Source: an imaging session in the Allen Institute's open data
# One lick, a surge or a dip: visual cortex in a mouse that ran, rested and quit

A mouse licks at a spout when it should not have. Nothing has changed on the screen and no water comes. In this session, what visual cortex did at that moment depended on what the animal had been doing beforehand. If it was sitting still, excitatory cells in two visual areas came out of a lull and were three to four times as active as without a lick. If it was running, the same population fell about a third quieter for half a second, then rebounded.

The contrast is visible because this mouse divided its hour unusually cleanly. It ran and worked, then rested and worked, then rested and ignored the task, while the same eight pictures kept flashing. Running held the circuit at a high, fairly steady gain. At rest, gain came in surges about a second long, and the surges continued after the licking had ended. Throughout, the cells reported which picture was on the screen, whether or not the mouse made use of the report.

## The circuit and the experiment

Primary visual cortex (V1) receives the eye's signals through the thalamus and passes them to neighbouring areas, among them the lateromedial area (LM). Excitatory neurons carry this traffic. How strongly they answer a given picture, their gain, is adjusted by local inhibitory cells and by long-range fibres that release acetylcholine and noradrenaline.

The Allen Institute imaged excitatory neurons in a five-month-old male mouse with the calcium indicator GCaMP6f, about eleven times a second. There were 266 cells in V1 and 159 in LM, at four depths from 75 to 373 µm, roughly from the top of layer 2 to the border of layers 4 and 5. Activity here means calcium events, which catch bursts better than single spikes. Responses to pictures are weighted by event size, and bracketed ranges are 95% confidence intervals.

The head-fixed mouse was free to run on a disc. A photograph appeared for 250 ms every 750 ms, with grey between, and repeated until another replaced it. Licking within 750 ms of a change earned water, and licking too soon postponed the next change. A few flashes were left out. The mouse knew the task but had never seen these eight photographs.

Responses began about 0.1 s after a picture appeared, and they were sparse. Of the 425 cells, 272 (64%) distinguished among the pictures. A typical selective cell gave 55% of its total response to one favourite, yet produced a detectable event on only one in ten flashes of it.

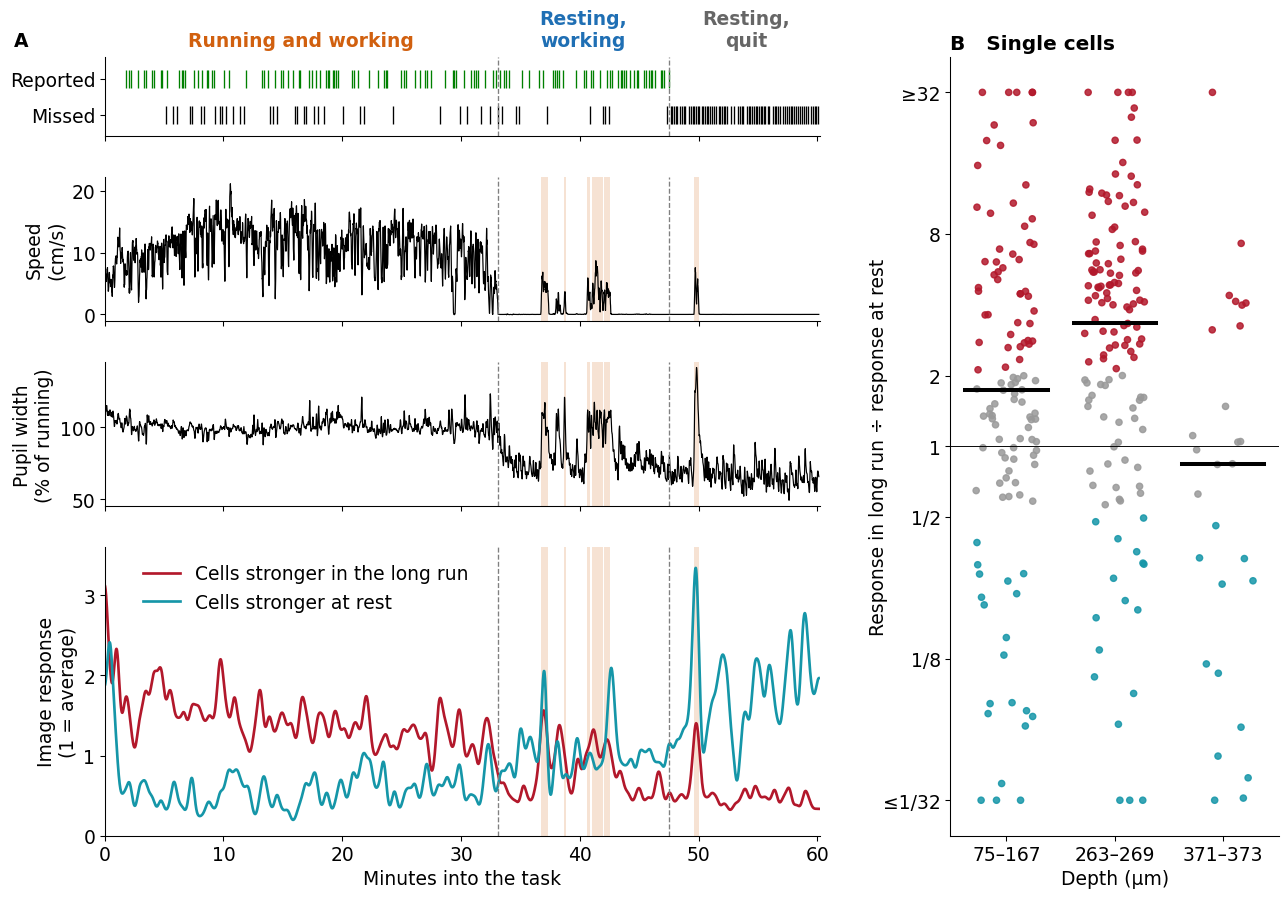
Panel A shows the three phases. For 33 minutes the mouse ran at about 11 cm/s. Leaving aside the first five minutes, it reported 72% of changes. It then stopped, apart from a few short bouts (shaded), and its pupil narrowed by 24%. Its performance did not suffer: while still, it reported 34 of 37 changes (92%). Guessing from the time since its last lick would have yielded only about 20% in either phase. At 47.5 minutes it quit, and it ignored all 75 remaining changes.

## 1. Half the selective cells respond twice as strongly during running

The median selective cell answered its favourite picture 2.2 times as strongly during the long run as at rest. Across all cells and pictures the rise was a more modest 1.5-fold. Individual cells ranged widely (panel B). In 139 cells (51%) the response was more than doubled during the run, and in 49 (18%) it was less than half. Each cell's bias held across independent sets of trials (rank correlation 0.71). Matching the direction of gaze between states left the median at 2.0.

Because running came first, a fading recording could mimic all this. The three minutes of late running bouts show that it did not for the boosted cells. Their responses collapsed when the mouse stopped and returned to about the long-run level when it moved again, even at only 4 cm/s. The pupil widened too, so the cause could be running or the arousal that comes with it.

The other group failed the same test. Cells that seemed to be suppressed by running were not suppressed in the late bouts. They fired 1.3 times as strongly as in the surrounding rest (0.9–1.9), and three times as strongly as in the long run. Movement as such therefore did not silence them. Their responses also doubled between working rest and quitting, with the mouse still in both. Some may simply have drifted into focus, since cells whose resting fluorescence brightened were somewhat more likely to favour the late, resting period.

Slow change also distorts the comparison of depths. The long run's advantage was 1.7-fold in the shallower cells, 3.3-fold near 265 µm and 0.84 in the 28 selective cells near 370 µm, where the images were blurriest. But the deep cells grew more responsive through the hour. Against the surrounding rest, the late bouts raised responses about twofold at every depth (1.8, 2.1 and 1.8, from top to bottom).

Other work shows that running raises visual gain and recruits several types of inhibitory neuron, in a way more complicated than simple release from inhibition (Pakan et al., 2016, eLife; Dipoppa et al., 2018, Neuron). A different inhibitory balance on each excitatory cell is a plausible source of some of the spread. In this mouse the extra gain was not needed for the task.

## 2. Around a lick, resting cortex surges and running cortex dips

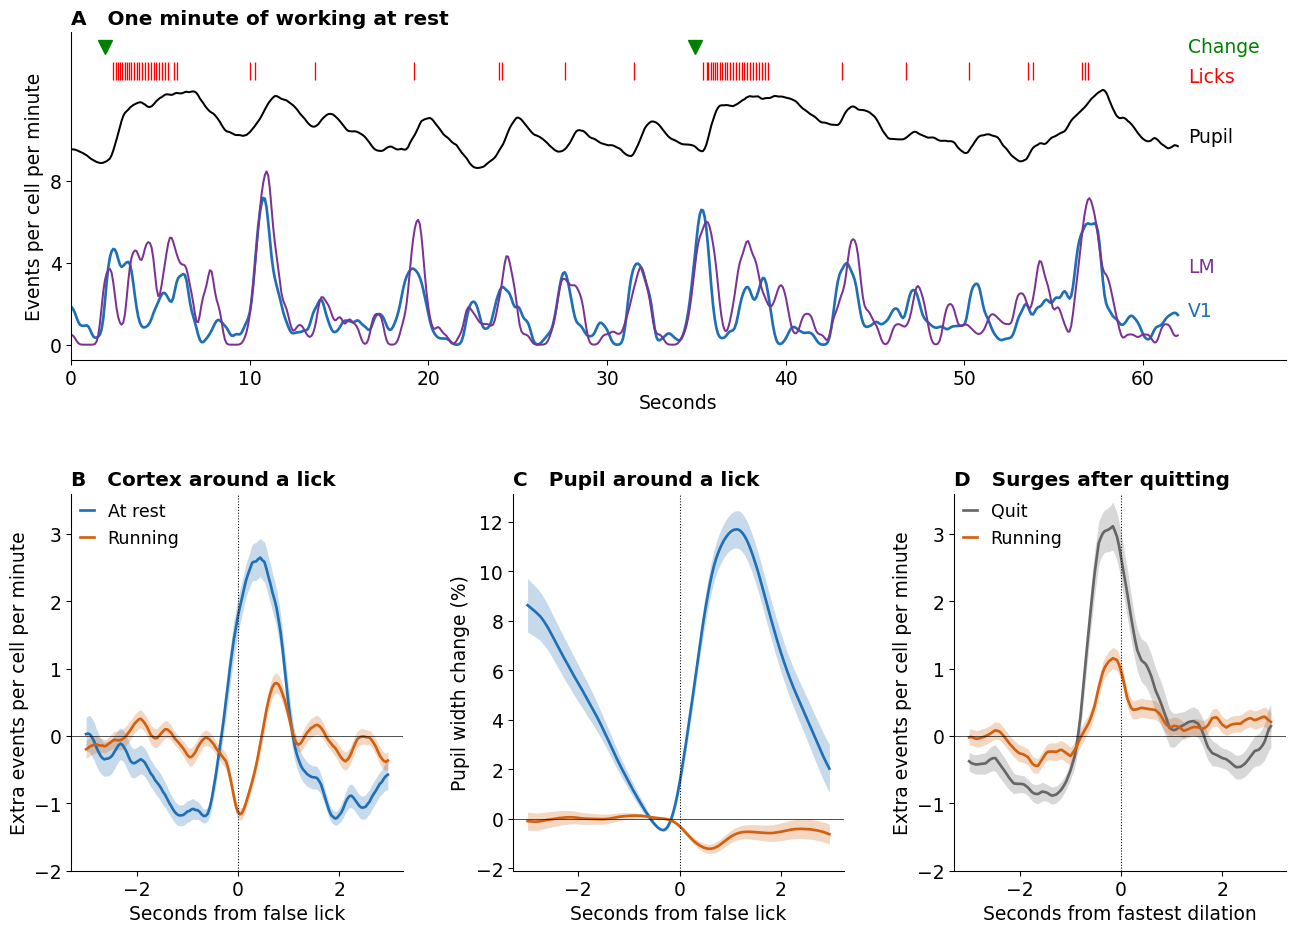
Panel A shows a minute of work at rest. Between rewards the mouse made false licks, usually single ones, a median of 4.0 s after its previous lick. V1 and LM rose together with nearly every one, and the pupil followed. Panels B and D show the activity left over once the usual response to the flashes is taken away.

Across 69 false licks at rest, cells went from 1.2 events per minute about a second before the lick to 4.7 just after it, a 4.0-fold rise (3.2–5.0). Activity rose on 67 of the 69 occasions, by a similar factor in V1 (4.0) and LM (3.8). Randomly chosen moments never gave more than 1.6. The surge was still sparse: about 21 of the 425 cells were active in it, against five in the lull.

The sequence began before the act. Ahead of a flash that drew a lick, cortex was about a quarter quieter than at other moments equally long after the previous lick. Activity started to climb about 0.4 s before the tongue touched the spout and subsided about a second afterwards. The pupil widened by 12%, peaking 1.1 s after the lick (panel C). The cells led the pupil, so extra light entering the eye cannot have started the surge.

During running, false licks brought no preceding lull and no dilation. For about half a second around the lick, activity was 34% lower (25–42%) than after matched flashes without a lick. The same comparison at rest gave a 3.3-fold increase (2.7–4.1). The running cells then rebounded to about 30% above their usual level, so that dip and rebound cancelled (panel B). The running mouse braked to lick, but equally hard braking without licking produced no dip.

The licks may also have had different triggers. During running, 83% fell between 0.33 and 0.58 s after a flash began, like answers to the picture. At rest only 32% did. Resting licks tended to come later and were only loosely tied to the flashes.

A fixed copy of the licking command cannot by itself explain such different patterns. The likelier account is that a lick at rest is part of a brief general arousal, which a running animal already has. Small body movements are known to predict activity in mouse V1 (Bimbard et al., 2023, Nature Neuroscience), and the early rise here may accompany preparatory movement rather than a decision. The cause of the dip is unknown, and because licks jolt the brain, tissue motion may contribute.

## 3. The surges multiply vision and outlast the licking

The surge scaled up whatever a cell was already doing. Cells whose favourite picture was being shown went from 4.9 to 18.7 events per minute. Selective cells that preferred another picture went from 0.74 to 2.8. Both rose 3.8-fold, so the pattern that identifies the picture was preserved. The rise survived full subtraction of the glow from surrounding tissue.

The surges did not need licks or rewards. After the mouse quit, its pupil still dilated abruptly about eight times a minute. On average, activity rose 3.6-fold (3.1–4.3) from the lull before each dilation (panel D), with almost no added brain motion. The smaller dilations during running came with only a 1.4-fold rise. Cells that surged most with licks also surged most with the lick-free dilations (rank correlation 0.57 among 53 sufficiently active cells).

These fluctuations were shared by the two areas. Beyond their common response to the flashes, V1 and LM were correlated at 0.36 during running, 0.70 during working rest and 0.68 after quitting. Chance was below 0.08. On a plain grey screen after the task, with no pictures to amplify, dilations brought only about a 1.5-fold rise, and the correlation fell back to 0.37 although the mouse stayed still.

Average rates hide this structure. Cells produced 3.3 events per minute during running and 2.4 during working rest. But resting cortex swung between lulls far below the running level and surges above it.

Other work links rapid pupil dilations to bursts in noradrenergic axons, and the sustained dilation of running to cholinergic axons (Reimer et al., 2016, Nature Communications). A reasonable guess is that steady cholinergic drive supported the running state here, and that noradrenergic pulses accompanied the surges. Neither transmitter was measured.

## 4. The change signal is strong but does not settle the choice

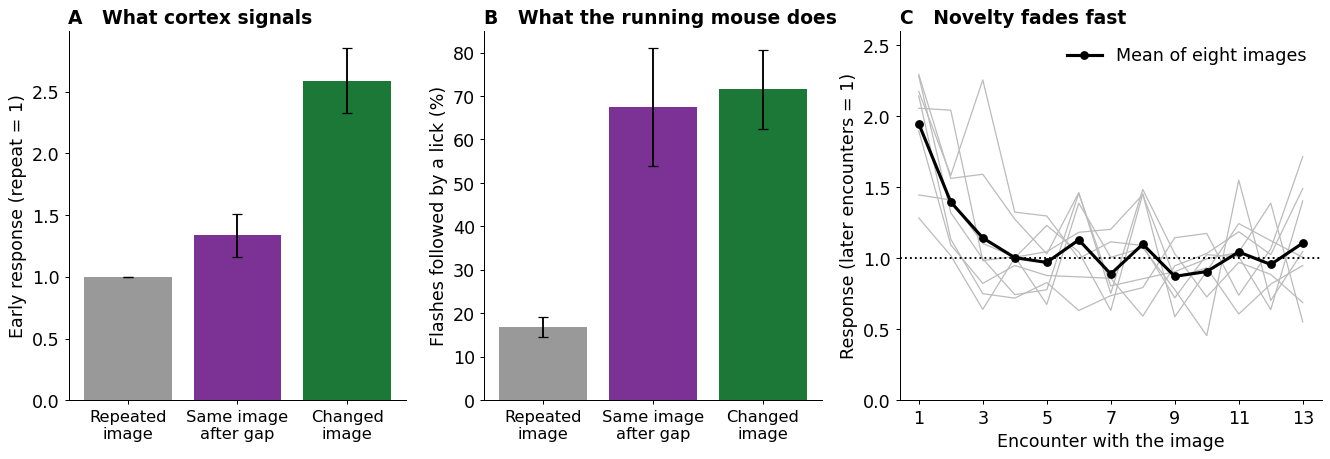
During the run, a changed picture evoked 2.6 times the response of a repeated one (2.3–2.9) within the first third of a second, before the mouse normally licked (panel A). The usual explanation is adaptation. Repetition weakens the synapses in use, and a different picture arrives through rested ones. Networks built on this principle reproduce mouse errors in this task, including licks at the picture that follows an omitted flash (Hu et al., 2021, PLoS Computational Biology).

This mouse made that error far more often than the size of its cortical response would suggest. When the same picture returned after an omission, the response recovered to only 1.3 times the repeat level. Yet the running mouse licked on 31 of 46 such flashes (67%), almost as often as it licked in time at real changes (72%) and four times as often as at ordinary repeats (17%; panel B). It licked during none of 33 omissions themselves. At rest it was fooled less often, on 7 of 23 occasions.

Misses point the same way. Of the running mouse's 27 misses, 13 were merely slow, with a lick just after the deadline. But the 11 changes that drew no lick for over two seconds still evoked 2.5 times the repeat response, against 2.7 for those reported. The pattern across cells identified the new picture on all 27 misses, judged on held-out trials. Repeats that drew a false lick during the run evoked no larger an early response than those that did not (ratio 0.98).

Even after the mouse quit, the cells identified 96% of changed pictures. The change signal did shrink, from 2.0 times the response to comparable repeats during working rest to about 1.5. But the response to the changes themselves kept 88% of its size (71–110%) while the response to repeats grew, so this is weak evidence for an effect of engagement.

A simple threshold on the summed activity of these cells cannot explain this mouse's choices. Circuits downstream probably also respond to a break in the rhythm, and decide whether to act at all. They might instead read particular cells that were not sampled.

## 5. Pictures lose their first novelty within about two encounters

An encounter here means one unbroken series of flashes of a picture. Over the first eight flashes of its first encounter, a picture drove 1.95 times the activity it would drive later in the run (panel C above). All eight pictures showed the excess, from 1.3 to 2.3 times, and V1 and LM showed it about equally. On average it fell to 1.4 on the second encounter and 1.1 on the third, and was gone by the fourth.

The excitement of starting the task, whose first five changes brought free water, explains only part of this. In the first three and a half minutes, pictures appearing for the first time gave their doubled response, while four returns of pictures already seen averaged 1.05. Allowing for elapsed time, speed and pupil size left a first-encounter factor of 1.6 (1.2–2.3).

This differs from the adaptation behind the change signal, which is renewed at every change. The first-encounter excess persisted across all eight flashes and then did not return in full, even after minutes of other pictures. Novel picture sets are known to drive more excitatory activity than familiar ones over whole sessions (Garrett et al., 2020, eLife). This session shows a component that is spent within minutes, though familiar pictures, which were not shown, might do the same on their first appearance of the day. Rapid, picture-specific weakening of excitation or strengthening of inhibition could produce it.

## 6. Different cells mark different lengths of nothing

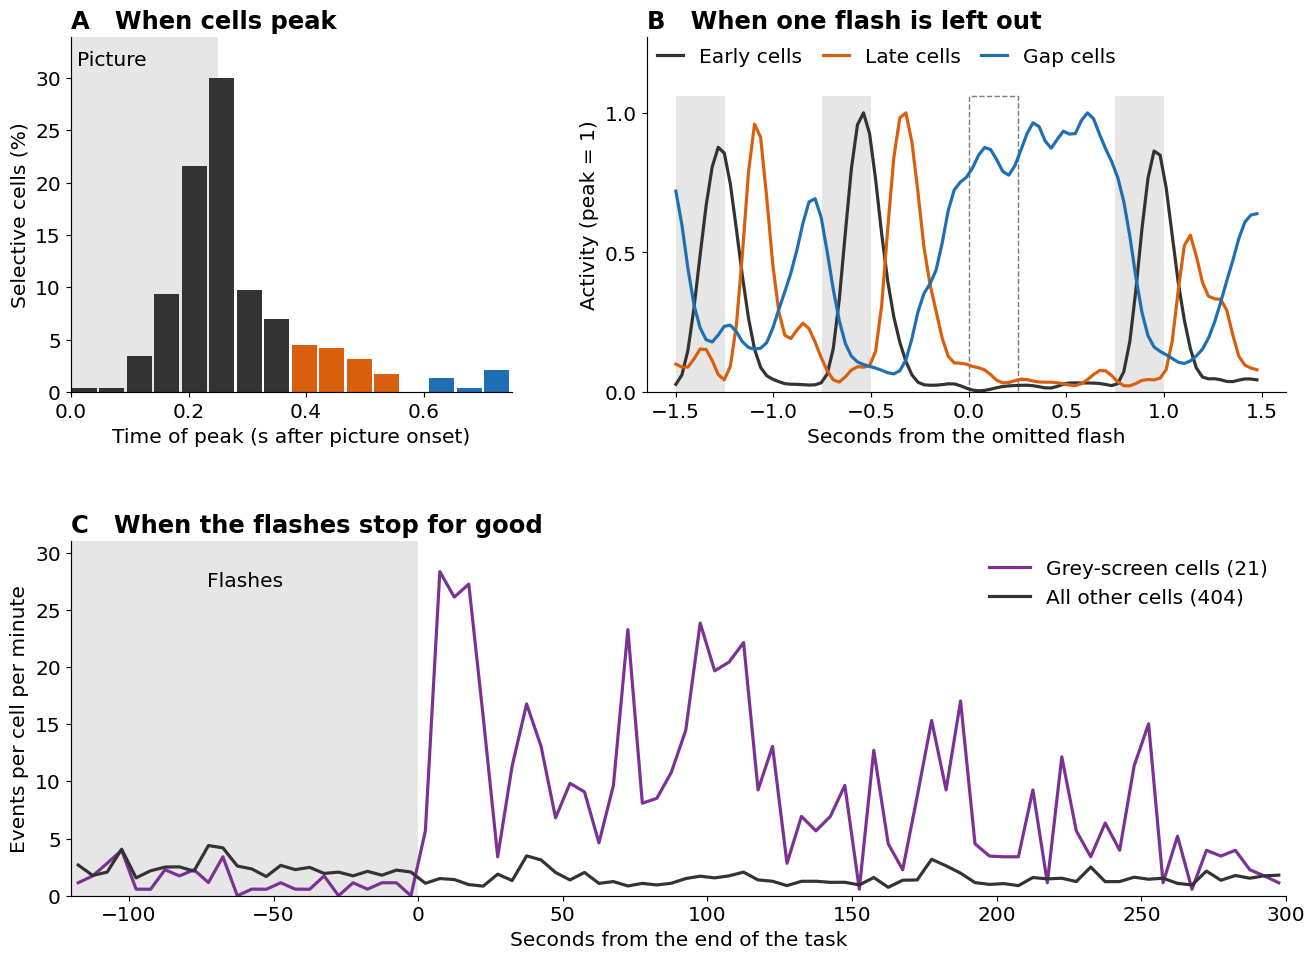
Most selective cells with a repeatable time course peaked about 0.23 s after their picture appeared. Another 14% peaked about 0.2 s later, when it had gone. These late cells formed the tail of a continuous spread rather than a separate class (panel A). They may respond to the disappearance of their picture or simply be slow, and a single flash duration cannot tell which.

Thirty cells (7%) did the reverse of the majority. Pictures silenced them, and they climbed through each grey interval. When a flash was omitted they stayed active until the next picture shut them off (panel B, where grey bars are pictures). Most levelled off, but about eight kept climbing, to 2.7 times their usual end-of-gap level. Since the climb begins in every ordinary gap, it need not signal surprise. Recovery from picture-driven inhibition would suffice. Such ramps are known mainly from VIP inhibitory cells viewing familiar pictures (Garrett et al., 2020). Here a few excitatory cells showed them with new ones.

When the flashes ended for good, these gap cells did not take over: 24 of the 30 were less active on the long grey screen than during the task. Instead an almost entirely separate set of 21 cells at least tripled its activity in both halves of the five grey minutes (panel C). Fourteen lay in LM, which held only 37% of the recorded cells. Some are probably chance members, since the same criterion typically picked out nine cells, and at times 20, in stretches of the task.

Their timing is more telling than their number. The group hardly changed for two seconds, then rose from about one event per minute to 28 at five to ten seconds, and continued in fading bouts, with one LM cell supplying nearly a third of the events. The other cells fell from 2.3 to 1.5. The mouse remained still, and its pupil did not widen as the cells woke. They were about three times as active as on the grey screen before the task, which hints at a rebound from an hour of suppression. The transition happened only once, so that reading is a guess.

## What one mouse can show

The three phases came once and in a fixed order, so state is partly entangled with time, thirst and slow drift of the tissue. The strongest results are those that repeated: the surges with licks and dilations, the dip and rebound with licks during running, and the recovery of responses whenever running resumed. Together they describe a circuit in which the picture determines which cells fire, while the animal's state, from second to second, determines how much. In this mouse, the circuit's dynamics were transformed when running stopped, while the work carried on. Giving up the work changed those dynamics much less.

